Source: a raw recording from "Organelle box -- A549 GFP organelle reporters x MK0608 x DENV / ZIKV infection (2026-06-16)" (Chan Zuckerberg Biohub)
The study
Live human A549 lung adenocarcinoma cells carrying one GFP organelle marker and one mCherry virus reporter are filmed with or without dengue or Zika virus, in MK-0608 (an inhibitor of viral genome replication) or DMSO vehicle.

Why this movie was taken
It is one of 9 uninfected, DMSO-treated control fields from well A4, to set beside MK-0608 and Zika wells. Top left: GFP-SEC61B (endoplasmic reticulum), maximum projection that may miss part of the cell depth. Top right: label-free phase, one plane. Bottom left: mCherry pAL17, a Zika translocation sensor; from general knowledge, such sensors are anchored in the ER and move to the nucleus when cut by viral protease. Bottom right: merge, GFP green, mCherry magenta. Spinning-disk confocal, 0.353 µm per pixel, four frames at 0, 6, 12 and 18 h after the first. Contrast is fixed across movies, gamma 0.7; bright parts can saturate. Bleaching, drift and focus are uncorrected; cells can move, divide or detach between frames. Fields of one well may overlap and are not independent replicates.

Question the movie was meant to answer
Without virus or drug, how do cell number and shape, the ER marker and the sensor's distribution look over 18 h, and does anything change?

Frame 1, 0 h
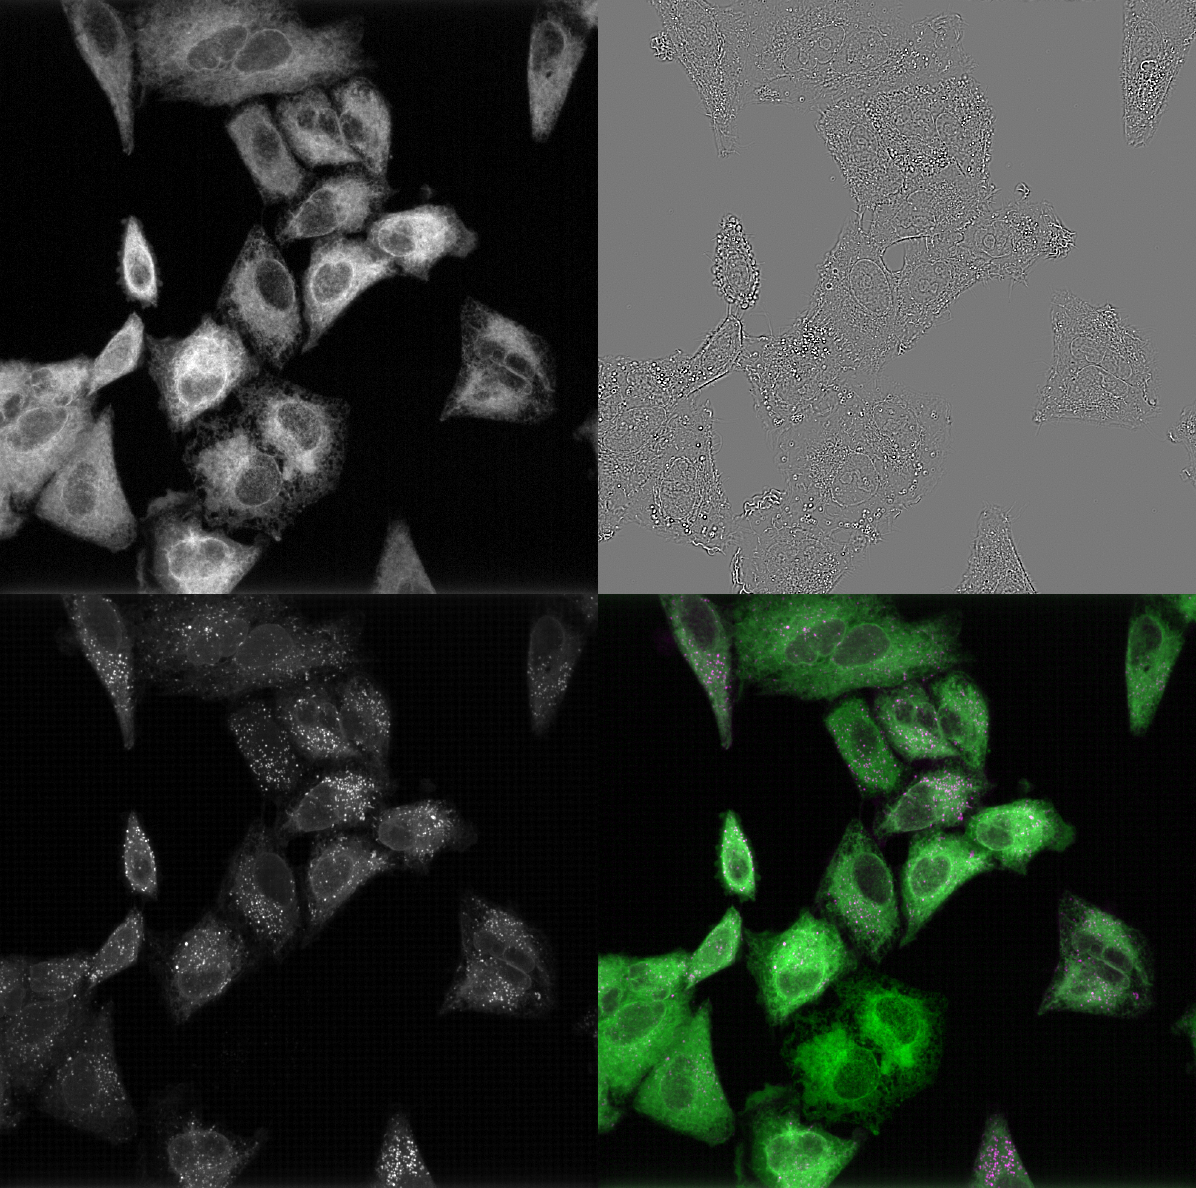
These A549 cells are adherent lung carcinoma cells whose ER, where flaviviruses make their polyprotein and build replication sites, is marked by GFP-SEC61B. SEC61B is a small tail-anchored subunit of the translocon that feeds new proteins into the ER, and its membrane continues into the nuclear envelope. The second reporter, pAL17, is thought to be held at the ER until viral protease frees mCherry to enter the nucleus. With no virus or drug here, the field tests how much the cells, ER and sensor change by themselves.

At 0 h the culture is subconfluent and looks healthy: about twenty-five cells, some cut by the field edge, cover a little under half the substrate, leaving room for migration and growth. None is fully rounded in mitosis, but one compact cell is rimmed with blebs and joined by thin strands to a small neighbour, perhaps recent daughters still spreading. SEC61B outlines each nucleus, is dense around it, and opens into a peripheral network in the flattest cells. The large cell at the top appears to hold more than one nucleus. The group standing apart on the right is two apposed cells, each with several or lobed nuclear profiles facing their shared border.

The sensor leaves nuclei darker than the ER-rich, puncta-rich cytoplasm beside them, but about as bright as the thinner peripheral cytoplasm, so a faint nuclear haze exists from the start; ER above or below the nucleus probably contributes. It also shows an ER-like haze, a nuclear rim and many cytoplasmic puncta, possibly mCherry accumulating in lysosomes, where it keeps fluorescing [PMC3931630], or aggregates. Two adjoining cells with clear SEC61B have almost no sensor, so expression is uneven and those cells could not report cleavage.

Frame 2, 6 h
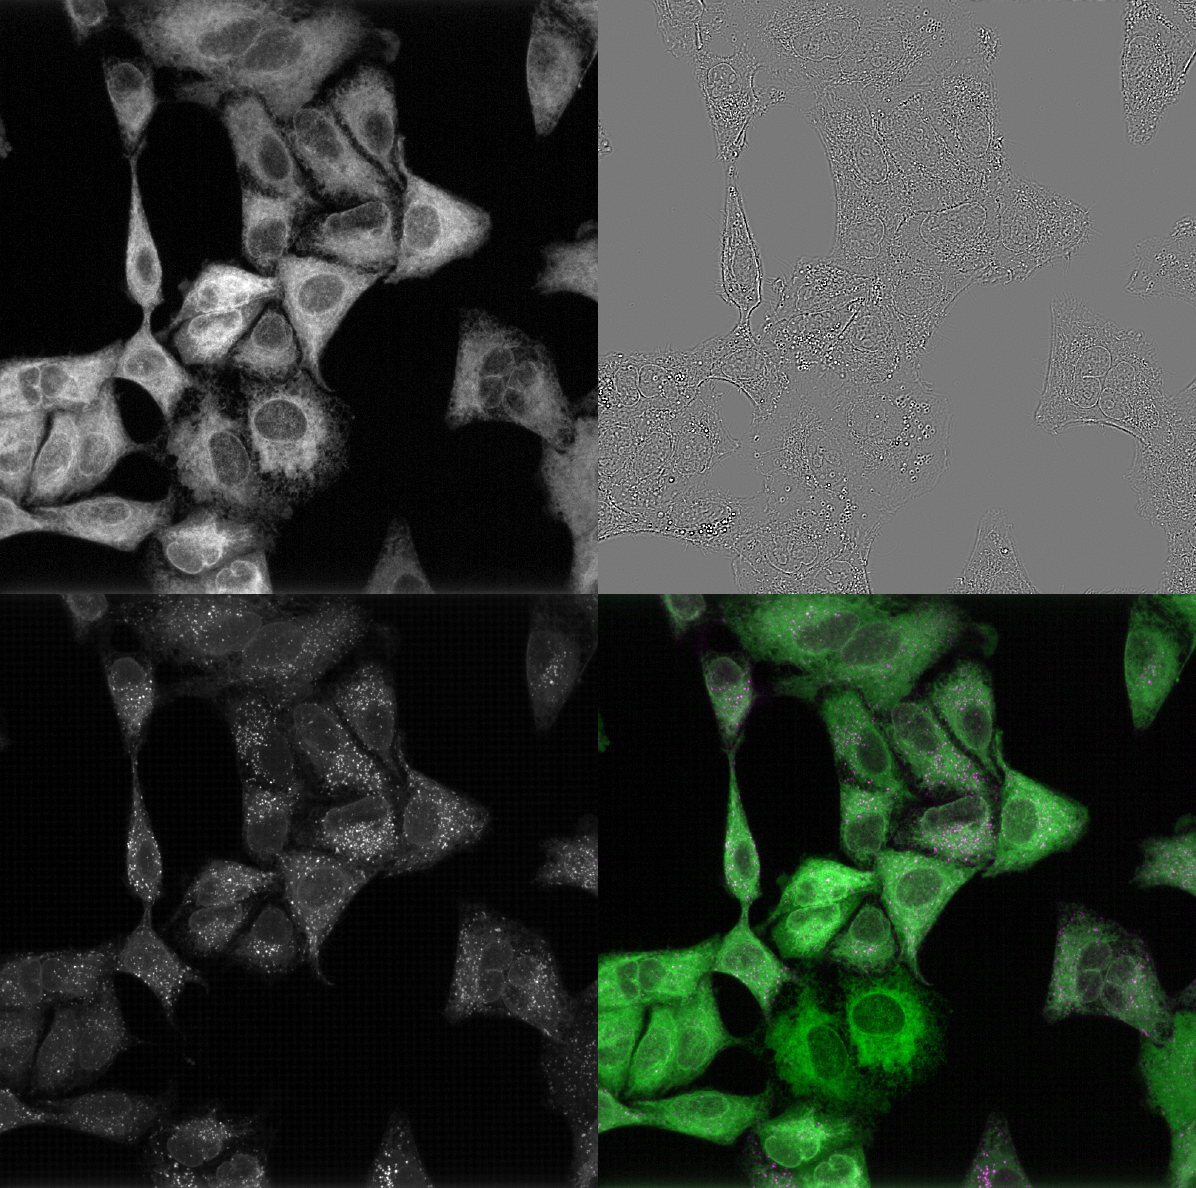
The uninfected culture is remodelling and probably growing: cells migrate, spread and make new contacts, and the field goes from about twenty-five cells to about thirty-five, covering just over half the substrate. Some of that gain is immigration, since cells have moved in along the right-hand edge. Division probably adds more. Two small, closely apposed cells with dense SEC61B now lie near where one similarly bright cell sat, as daughters would, but no mitosis was caught and six hours is long enough for neighbours to swap places.

The compact blebbing cell has lost its blebs and stretched into a spindle, keeping the thin link to its small neighbour and gaining a second tether at its other end, consistent with post-mitotic or migratory spreading and traction along new contacts. The central cluster has packed together.

SEC61B still marks nuclear envelopes and a continuous ER, without obvious collapse. The pair on the right remains two cells; each shows two close nuclear profiles pressed against the shared border, so both are binucleate or have deeply lobed nuclei.

The sensor remains mostly in cytoplasmic puncta, and nuclei are no brighter relative to cytoplasm than at the start, so these rearrangements alone do not mimic cleavage. The sensor-negative pair stays negative.

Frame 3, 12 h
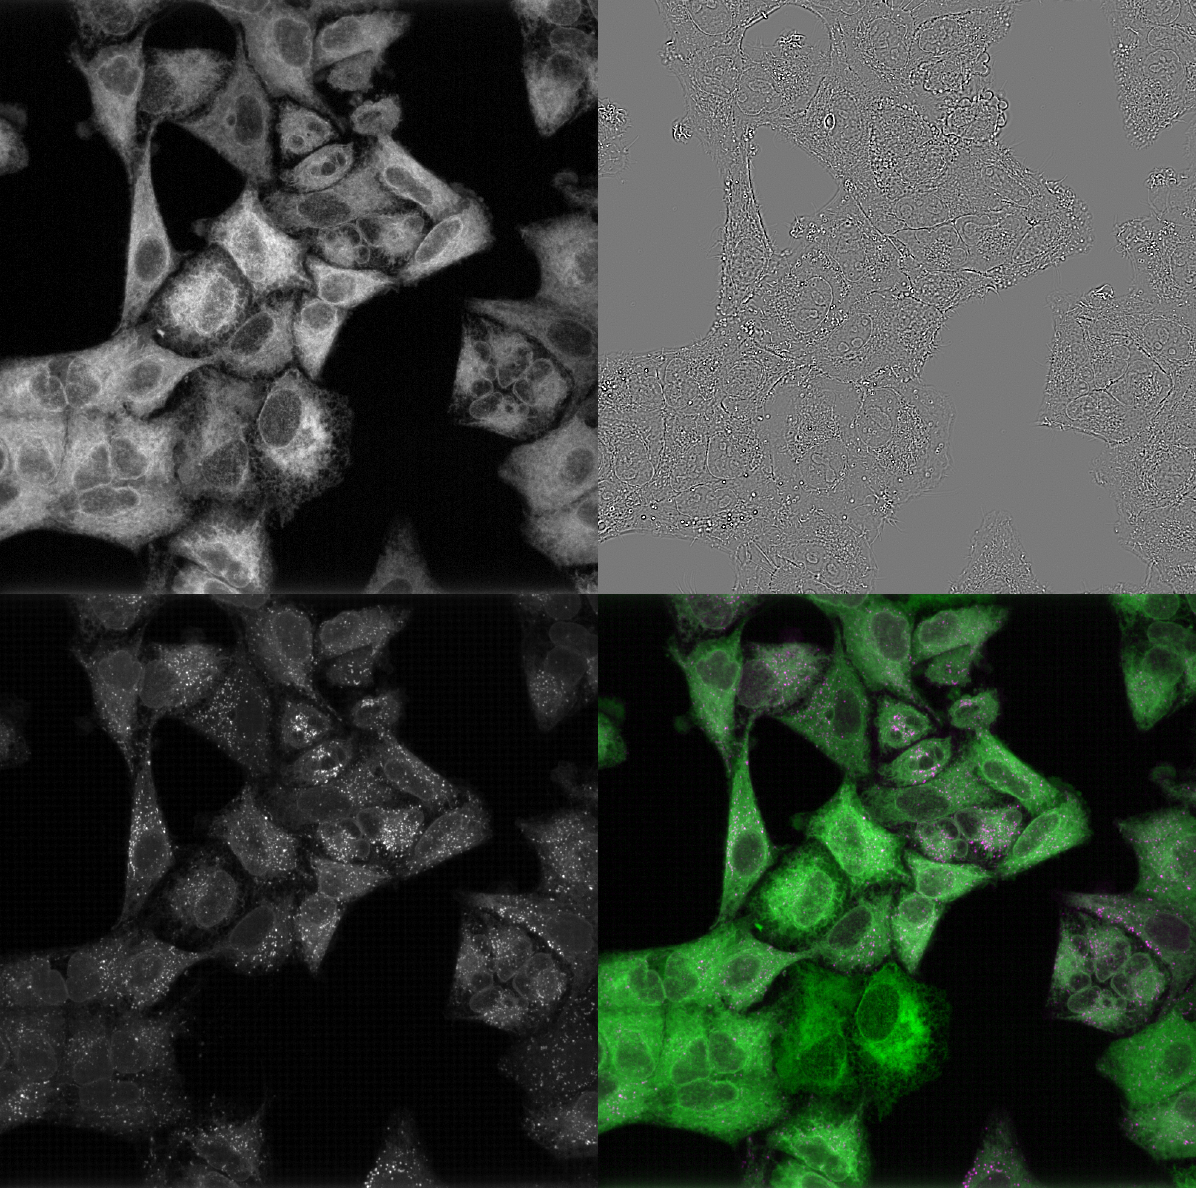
The uninfected culture is clearly still proliferating, and the field now holds about fifty cells. Some have probably only just divided: in the upper centre, two cells that were spread at 6 h are replaced by two close pairs of much smaller cells. One pair is contracted and blebbing, the other dense with small nuclear profiles and clumped sensor puncta, as expected of daughters re-forming nuclei and respreading after mitosis. Two further pairs sit where single triangular cells were, at the right-hand tip of the central cluster and at its lower edge. Migration also contributes: the bright pair from 6 h has separated, the left cluster has closed its gaps, and smaller cells occupy the large binucleate cell's former place, its fate unresolved.

Abnormal nuclei do not stop division. The two cells on the right are now probably four, since cell borders part four ER masses, each with its own nuclear profiles turned toward the centre. A puncta-rich central cell with one folded nucleus has likewise been replaced by two puncta-rich cells separated by a border. Most of these apparent daughters carry several small profiles, consistent with missegregated chromosomes forming micronuclei, or with lobulation; membrane labelling alone cannot distinguish them.

The ER remains continuous, and sensor puncta stay cytoplasmic. Faint nuclear haze is no stronger than nearby ER-rich cytoplasm, so there is still no convincing cleavage-like translocation, even with abnormal nuclei.

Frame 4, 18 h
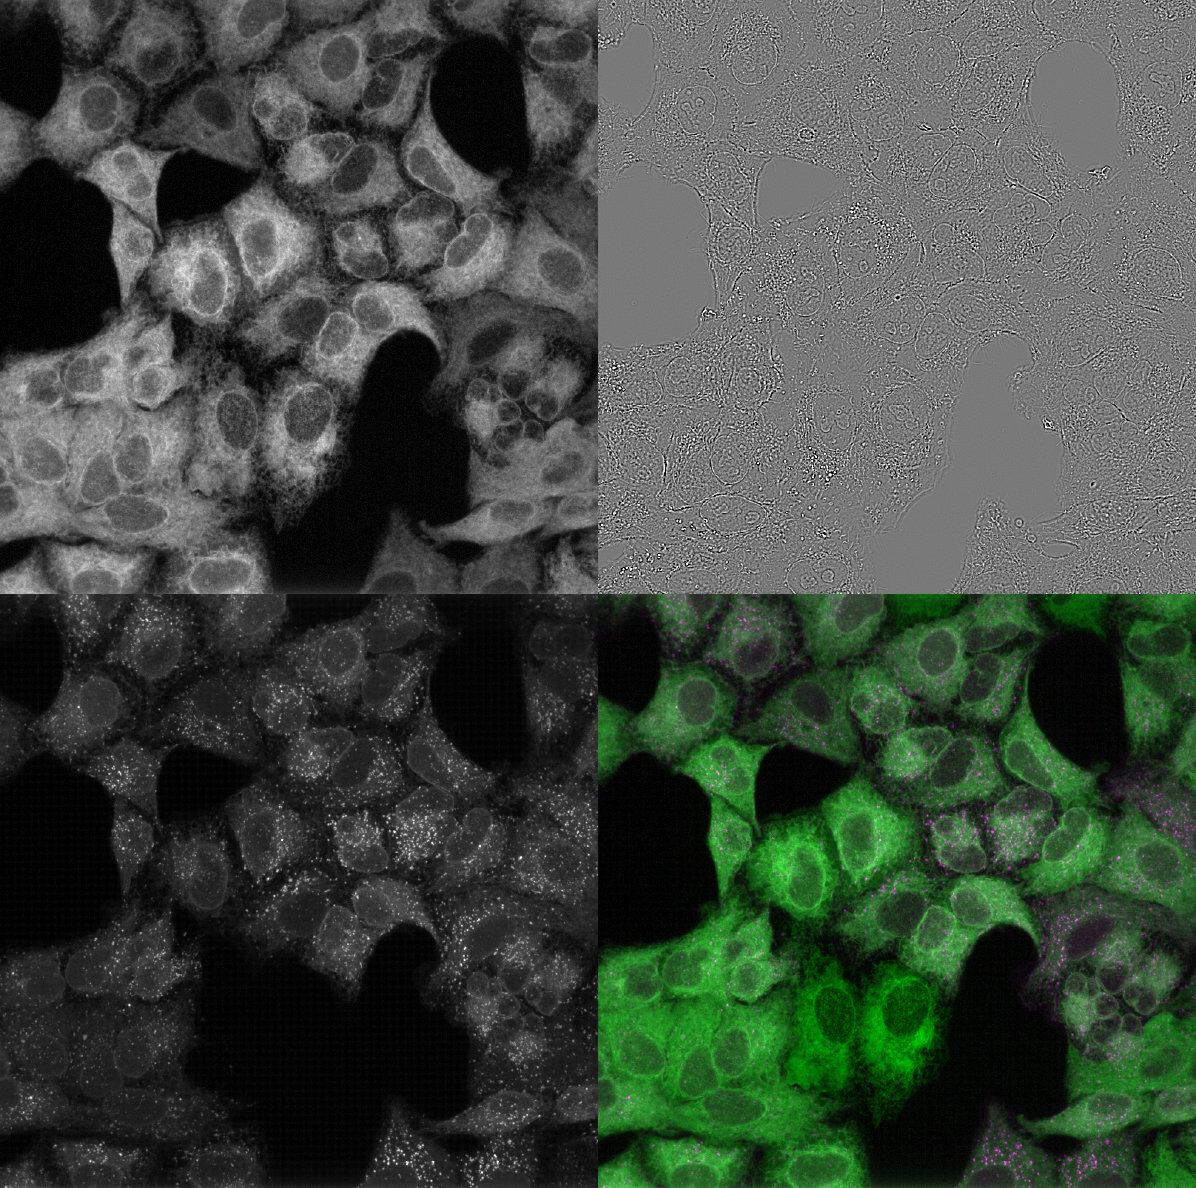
The uninfected culture is nearing confluence: the field now holds well over fifty cells, about double the starting count, and cells cover over four-fifths of the substrate. They have closed the upper part of the channel between the central cluster and the right-hand group, leaving shrinking islands of bare substrate. The smooth concave edge beside the probable daughters from 12 h suggests actomyosin tension between adhesions.

Division probably continues, with two small cells end to end where the tethered spindle cell lay and another close pair in the left cluster. Immigration also contributes, and no cell is caught in mitosis. In the upper centre the small blebbing and compact cells are gone, and flatter cells with larger, often lobed nuclei occupy their place, as expected if those were daughters completing nuclear growth and respreading.

The group on the right keeps its ring of SEC61B-lined nuclear profiles, still crossed by cell borders, so the abnormality persists into probable daughters rather than being a passing nuclear reassembly stage. Two puncta-rich central cells with lobed nuclei also remain near where the 12 h pair lay.

SEC61B still shows intact ER and nuclear envelopes. Sensor puncta remain cytoplasmic; nuclear haze stays below that of ER-rich cytoplasm, and the sensor-negative pair stays negative. Over 18 h, growth, crowding and abnormal nuclei therefore produced no convincing cleavage-like signal, a useful baseline from one field.

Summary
Uninfected A549 cells grow as migrating, adherent carcinoma cells. GFP-SEC61B, a translocon subunit, marks their ER and nuclear envelope. The sensor is thought to stay at the ER until viral protease releases mCherry, as in a published ER-anchored reporter whose nuclear signal did not rise in uninfected cells [PMC9640912].

At 0 h, about twenty-five cells cover a little under half the substrate. By 6 h there are about thirty-five: cells have entered, the central cluster has packed together, and a compact blebbing cell has stretched between neighbours. By 12 h, about fifty are present; small blebbing or compact pairs, and close pairs where single cells lay, indicate recent division. By 18 h, well over fifty cover over four-fifths of the substrate, and the central and right-hand groups have joined. Division and immigration probably both contribute, but no mitosis was caught.

Throughout, SEC61B outlines nuclei and a continuous ER, denser around nuclei and reticular in flat margins. Sensor puncta stay cytoplasmic. On the right, two cells with several or lobed nuclear profiles from 0 h have probably become four by 12 h, and the abnormality persists at 18 h.

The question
Largely answered for this field. Without virus or drug, cell number about doubles, and cells change from spread, separate shapes to a packed, near-confluent layer (0 versus 18 h). The ER marker keeps its organisation and its typical brightness changes little, although it varies between cells. The sensor remains mostly punctate and cytoplasmic. Nuclei carry a faint haze at all four times, including 0 h: about two-thirds as bright as ER-rich cytoplasm and similar to thinner cytoplasm, with no sustained rise. By contrast, selected bright nuclei in one Zika-infected DMSO field at 18 h are about three to eight times brighter than their ER-rich cytoplasm. Weak background nuclear signal is therefore present, but translocation of that size is not. Six-hour gaps prevent measuring division or death rates, and one field cannot represent all controls or show a drug effect.

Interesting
1. The right-hand group is a dividing family with abnormal nuclei, not one multinucleate cell: phase borders separate two cells at 0 h and about four at 12 h. I am confident of the borders and the persistence; shared descent is likely. The profiles could be micronuclei after missegregation, several nuclei per cell, or lobes of one. DNA and lamin labelling with z-stacks would separate these, and imaging every few minutes could show their origin.

2. The sensor-negative pair remains two cells, without visible division, while the field roughly doubles. They may be slow-cycling or arrested, and may have lost or silenced the sensor. Their lack of sensor is clear; their identity across gaps is likely, and arrest is speculative. Longer tracking, a cell-cycle reporter and transgene sequencing would test this.

3. Sensor puncta vary greatly between cells. One puncta-rich central cell at 6 h is replaced by two puncta-rich neighbours with abnormal nuclei at 12 h, so the load is probably inherited. Puncta could be lysosomal mCherry or aggregates, and the nuclear link may be coincidental. LAMP1 co-imaging, and scoring puncta against nuclear shape across all control fields, would test both ideas. A cleavage-resistant sensor would test whether the faint nuclear haze reflects cleavage.

